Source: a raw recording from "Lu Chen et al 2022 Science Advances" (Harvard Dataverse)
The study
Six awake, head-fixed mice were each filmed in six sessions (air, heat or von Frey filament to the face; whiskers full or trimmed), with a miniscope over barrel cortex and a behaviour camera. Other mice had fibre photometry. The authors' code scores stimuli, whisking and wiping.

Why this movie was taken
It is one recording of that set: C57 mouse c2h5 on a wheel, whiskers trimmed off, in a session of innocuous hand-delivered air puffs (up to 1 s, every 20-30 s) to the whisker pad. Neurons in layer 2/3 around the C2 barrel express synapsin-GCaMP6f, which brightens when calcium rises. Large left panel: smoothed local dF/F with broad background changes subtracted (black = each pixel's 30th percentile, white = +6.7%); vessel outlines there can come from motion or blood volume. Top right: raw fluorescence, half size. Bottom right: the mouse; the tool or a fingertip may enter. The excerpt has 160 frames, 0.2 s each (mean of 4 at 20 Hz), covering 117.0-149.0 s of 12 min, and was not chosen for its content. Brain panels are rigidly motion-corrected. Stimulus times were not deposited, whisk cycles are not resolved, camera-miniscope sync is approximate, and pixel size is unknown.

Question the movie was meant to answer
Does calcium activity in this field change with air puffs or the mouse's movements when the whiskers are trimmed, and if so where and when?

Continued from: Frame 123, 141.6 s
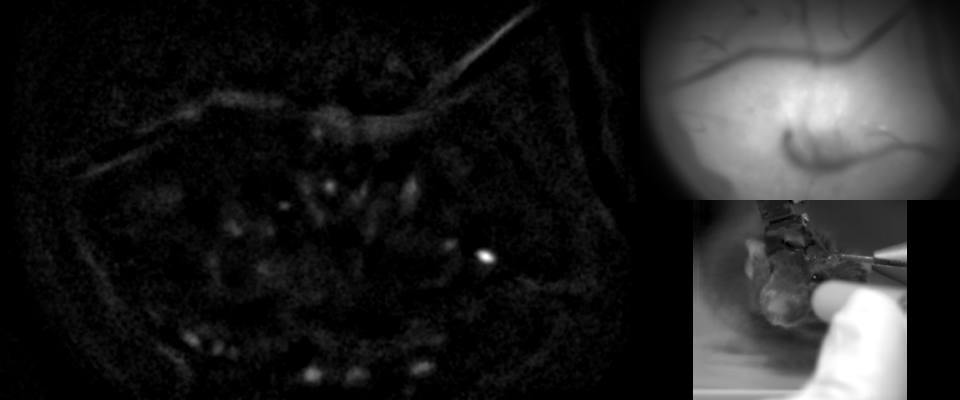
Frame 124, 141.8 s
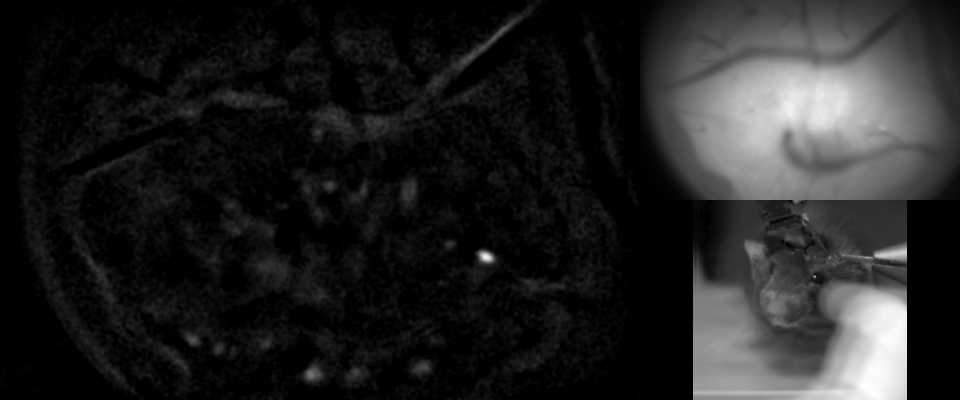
Layer 2/3's field-wide signal peaks as the mouse's second blink-like reaction ends, as it did at 121.2 s but more weakly. Raw fluorescence is about 6% above its level at 140.9 s over nearly the whole field, when the hand was already at the cheek. The earlier still hand caused no such rise, so diffuse neuropil calcium is likelier than stray light alone. The eye beside the fingertip goes from partly open to round within 0.2 s, but the visible ear has not regained its upright resting shape. The trunk swings away from that ear's side, so the reaction has passed into a body movement, while the blurred hand starts to move off the cheek.

Against this brighter surround, single sources lose contrast: the brightest margin source has dropped by about a third since 141.4 s, through GCaMP6f decay, reduced firing or the subtraction itself. The saturated soma stays bright, still apparently independent of the reaction. The small central sources weaken already.

One arm of the large vessel changes from bright to dark-edged in a single frame, too fast for blood volume alone. Its midline hardly moves, so uneven broad brightening may contribute, leaving the faint new patches uncertain.

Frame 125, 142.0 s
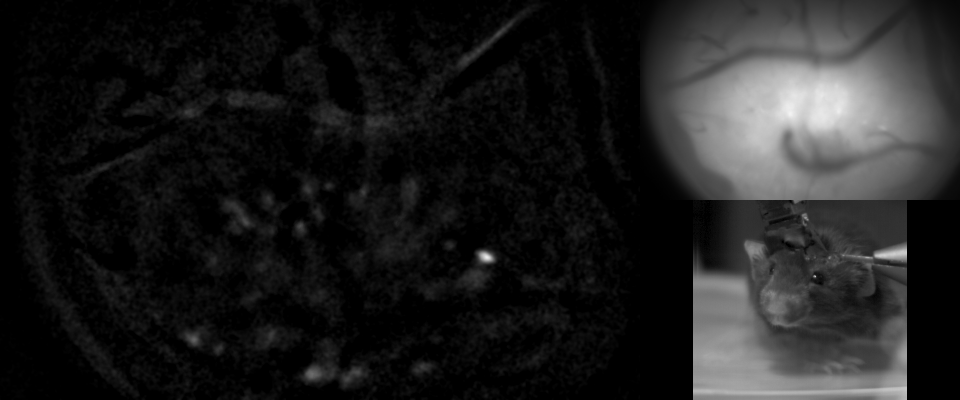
Layer 2/3 begins to recruit a central group as the hand withdraws, while the margin sources stay active. Small soma-like sources that were faint or absent at 141.8 s become distinct in a loose cluster near the middle of the field, although the elongated source beside them dims. Central recruitment therefore grows after the reaction, though partly in different cells from those at 141.6 s. The brightest margin source also strengthens slightly, which slow GCaMP6f decay cannot explain, so some cells there probably fired again. The saturated soma changes little.

The field-wide signal is falling but is still about 4% above its level at 140.9 s, although the hand has left the face; a lingering decay suits calcium better than light scattered from the hand. The mouse's eye stays round and open, its trunk has swung back beside the head, and its forepaws are blurred, so it is still moving. As after the first reaction, central activity follows the facial event and accompanies movement. Movement, arousal or delayed trigeminal input could drive it. Vessel edges change again within one frame as the broad signal falls, so the weakest central points need confirmation.

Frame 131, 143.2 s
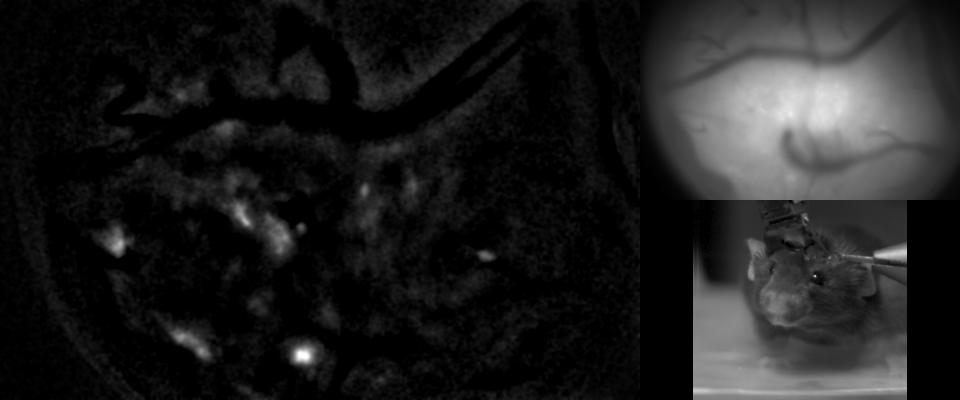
Layer 2/3 builds a second, stronger wave after the hand has left, as it did near 122.2 s, while the mouse steps with its eye open: the paws appear on one side, then the other, and the trunk swings. The central group noted at 142.0 s proves real. A compact soma peaks by 142.4 s and then fades, the elongated source beside it brightens until about 142.8 s, and a broader neighbour emerges from 142.6 s and keeps growing. Along the margin, a patchy signal condenses into a saturated, soma-like source, and another source near the field edge rises steadily. These rises over several frames suggest repeated firing, while the long-saturated soma across the field finally dims. The brief field-wide signal is gone by 142.4 s, so this wave belongs to local groups.

Two similar sequences strengthen the link to post-stimulus movement or arousal, although delayed trigeminal input remains possible. The large vessel's shadow again deepens steadily, by about 13–15% since 141.2 s, and its midline moves very little. The same slow course followed the first reaction, so raised blood volume is the likeliest cause; the abrupt changes in its outline probably come from small shifts and from display clipping.

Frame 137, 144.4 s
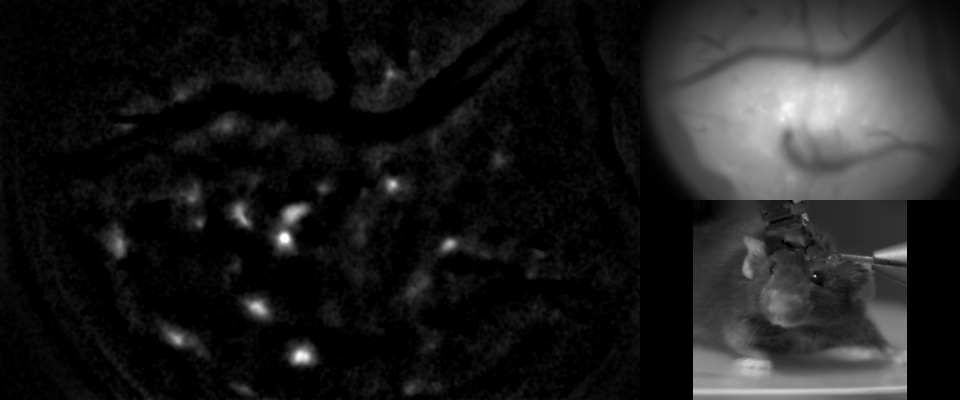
Layer 2/3 extends the wave that followed the hand's withdrawal, adding compact sources as the mouse makes another large body swing. The broad central neighbour sharpens from 143.6 s into a very bright, soma-like source with a separate curved one beside it, so the earlier patch probably blurred several cells or neuropil. A soma between this group and the margin jumps between 143.8 and 144.2 s. Another nearer the large vessel emerges at about the same time, and small bright points in the raw field support real calcium rises. The saturated margin source barely dims, probably through repeated firing.

Across the field, the long-active soma fades as a nearby one brightens by 144.4 s, another local handover. The central rise begins before the trunk, behind the head at 143.8 s, swings toward the visible ear's side, so this swing did not start it. The two newer somata rise with the swing, so movement-related input could have recruited them, as could local excitation or lingering arousal. No hand returns.

The large vessel's shadow passes its deepest point near 143.5 s, about 2 s after the eye closed, and then slowly eases, as expected for blood volume. Its side branches change outline during the swing, so small shifts contribute too.

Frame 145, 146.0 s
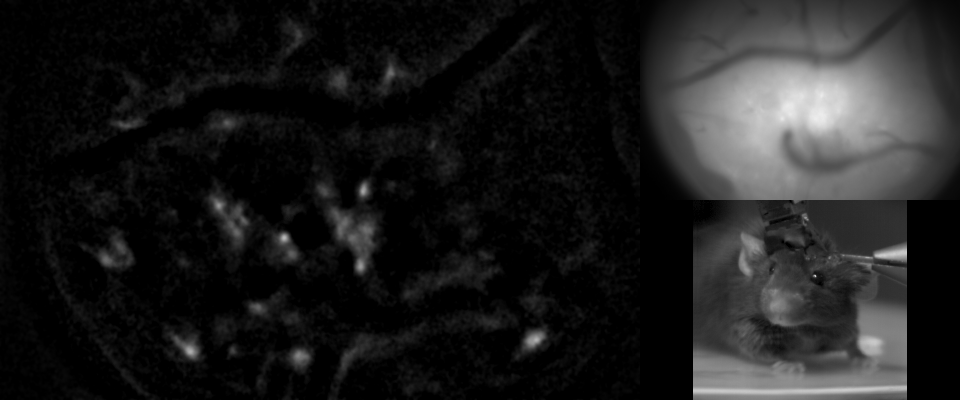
Layer 2/3 hands activity from the compact central cells to a broader neighbouring group, so the post-withdrawal wave is turning over as it declines. The very bright soma and the source touching it dim steadily, and the saturated margin source also weakens; losses this gradual fit tapering firing plus GCaMP6f decay. Toward the large vessel's side, faint haze at 144.6 s grows into a patchy signal by 145.0 s, with compact points that probably mark several cells within active neuropil. A soma at its edge is bright by 145.2 s. Far from this group, another source climbs from faint at 145.0 s to bright by 146.0 s.

The mouse largely holds its leaning posture until 145.4 s, then swings its trunk back by 145.8 s. The handover therefore starts before that swing, favouring local excitation or lingering arousal, with no hand present.

The large vessel's darkness eases and the curved vessel's outline brightens, compatible with falling blood volume or displacement, so haze along the curved vessel is doubtful neuronal signal.

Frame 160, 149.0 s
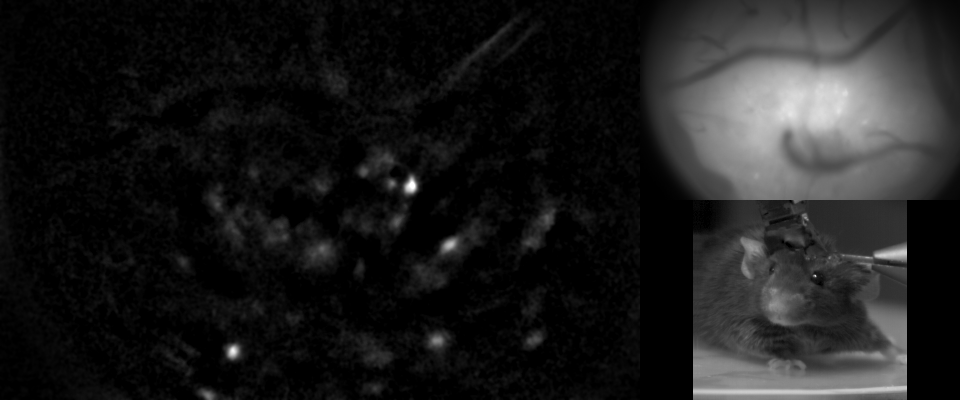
Layer 2/3 quiets while the mouse holds its posture, then re-ignites once the animal shifts its paws again, with no hand near its face. The broad central group loses most of its signal by 147.0 s and the field is dim by 147.6 s, consistent with tapering firing and GCaMP6f decay. The paws blur and the body extends sideways by 148.0 s, several compact sources are distinct by 148.4 s, and three somata are near or at the top of the scale by 149.0 s. This order fits movement or arousal input, but internal network activity could also contribute.

Two of those three somata had flickered on at 146.4 s and dimmed, so the cortex re-engages some recently active cells as well as new ones. No field-wide jump accompanies this paw shift, unlike the two facial reactions.

The large vessel's dark outline largely disappears, but its shadow is still deeper than before the second reaction, so blood volume has probably only partly recovered. Across the excerpt, both facial reactions bring a brief field-wide rise plus selective recruitment, yet much single-cell activity occurs without a visible stimulus, and two reactions cannot separate touch from movement or arousal.

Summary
Layer 2/3 of barrel cortex receives facial touch through brainstem and thalamus, while inhibition, motor and arousal inputs shape which cells fire. In this movie, small, changing sets of neurons raise calcium while most of the field stays near its local baseline. At 117.0 s a few sources are already active in the sitting mouse. From 120.4 s the mouse shifts beside the hand, and at 120.8 s it narrows its eye and folds its ear. Scattered cells brighten, and raw fluorescence rises almost everywhere, peaking about 16% higher at 121.2 s. A wave of local groups follows from 121.8 s without the hand, and activity passes between groups until about 127.5 s. The field quiets near 130 s during rest, and re-engages from 130.5 s and through later movement. At 140.7 s the approaching hand evokes no obvious recruitment. A second defensive reaction at 141.2–141.6 s accompanies margin activity and a weaker field-wide rise of about 6% at 141.8 s; another local wave builds at 142.4–144.4 s. Activity falls by 147.6 s and re-ignites after paw movement by 149.0 s.

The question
This movie answers the question partly. With trimmed whiskers, calcium still changes around both facial reactions, in two ways. A brief field-wide rise, probably diffuse neuropil signal, peaks at 121.2 and 141.8 s. Selective recruitment appears in scattered sources at 120.4–120.8 s and margin sources at 141.2–141.6 s, then in central and other groups at 121.8–123.8 and 142.4–144.4 s, during movement after the hand leaves. Self-initiated movement also accompanies local recruitment (131.5–135.7 and 148.4–149.0 s), but with only small, slow field-wide changes. The approaching hand alone (140.3–140.9 s) does not brighten the field. Rest often coincides with quieting, yet some cells rise during stillness (130.5 s). Two reactions, invisible puffs and approximate synchronization cannot separate touch from startle, movement or arousal, and no untrimmed session of this mouse was compared.

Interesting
1. Each reaction brings a field-wide rise lasting under a second, then a wave of local groups about 1–3 s later. The other trimmed recordings disagree: in mouse c2h4 an eye closure beside the tool comes with a rise of about 9%, but in mouse c2h6 two eye closures with a hand and body movement bring none. So neither the hand's presence nor jerking is enough, and the response is not obligatory. Confidence in the sequence is moderate to high, in a neuropil origin moderate, and in its cause low. Many logged puffs, sorted by movement and pupil size, with a calcium-insensitive channel, would test it.

2. Neighbouring somata take turns: one hands over to its partner between 137.7 and 138.7 s, regains the lead by 140.1 s, and stays bright through the reaction at 141.8 s. Local inhibition or independent firing could explain this. Confidence in the exchange is moderate, and in an inhibitory mechanism low. Two-photon imaging with labelled interneurons, compared with shuffled cell pairs, would test it.

3. The large vessel's shadow deepens by about 15% after each reaction, is deepest about 2 s after the eye closes (near 123.0 and 143.5 s), and recovers over several seconds; it changes only 1–3% in later self-initiated movement. Its midline barely moves, so rising blood volume is likelier than displacement, with moderate confidence. Haemoglobin in barrel-cortex surface vessels also rises over about 3 s after running starts (PMC11931294). Reflectance imaging of vessel diameter alongside a calcium-insensitive fluorophore would confirm it.

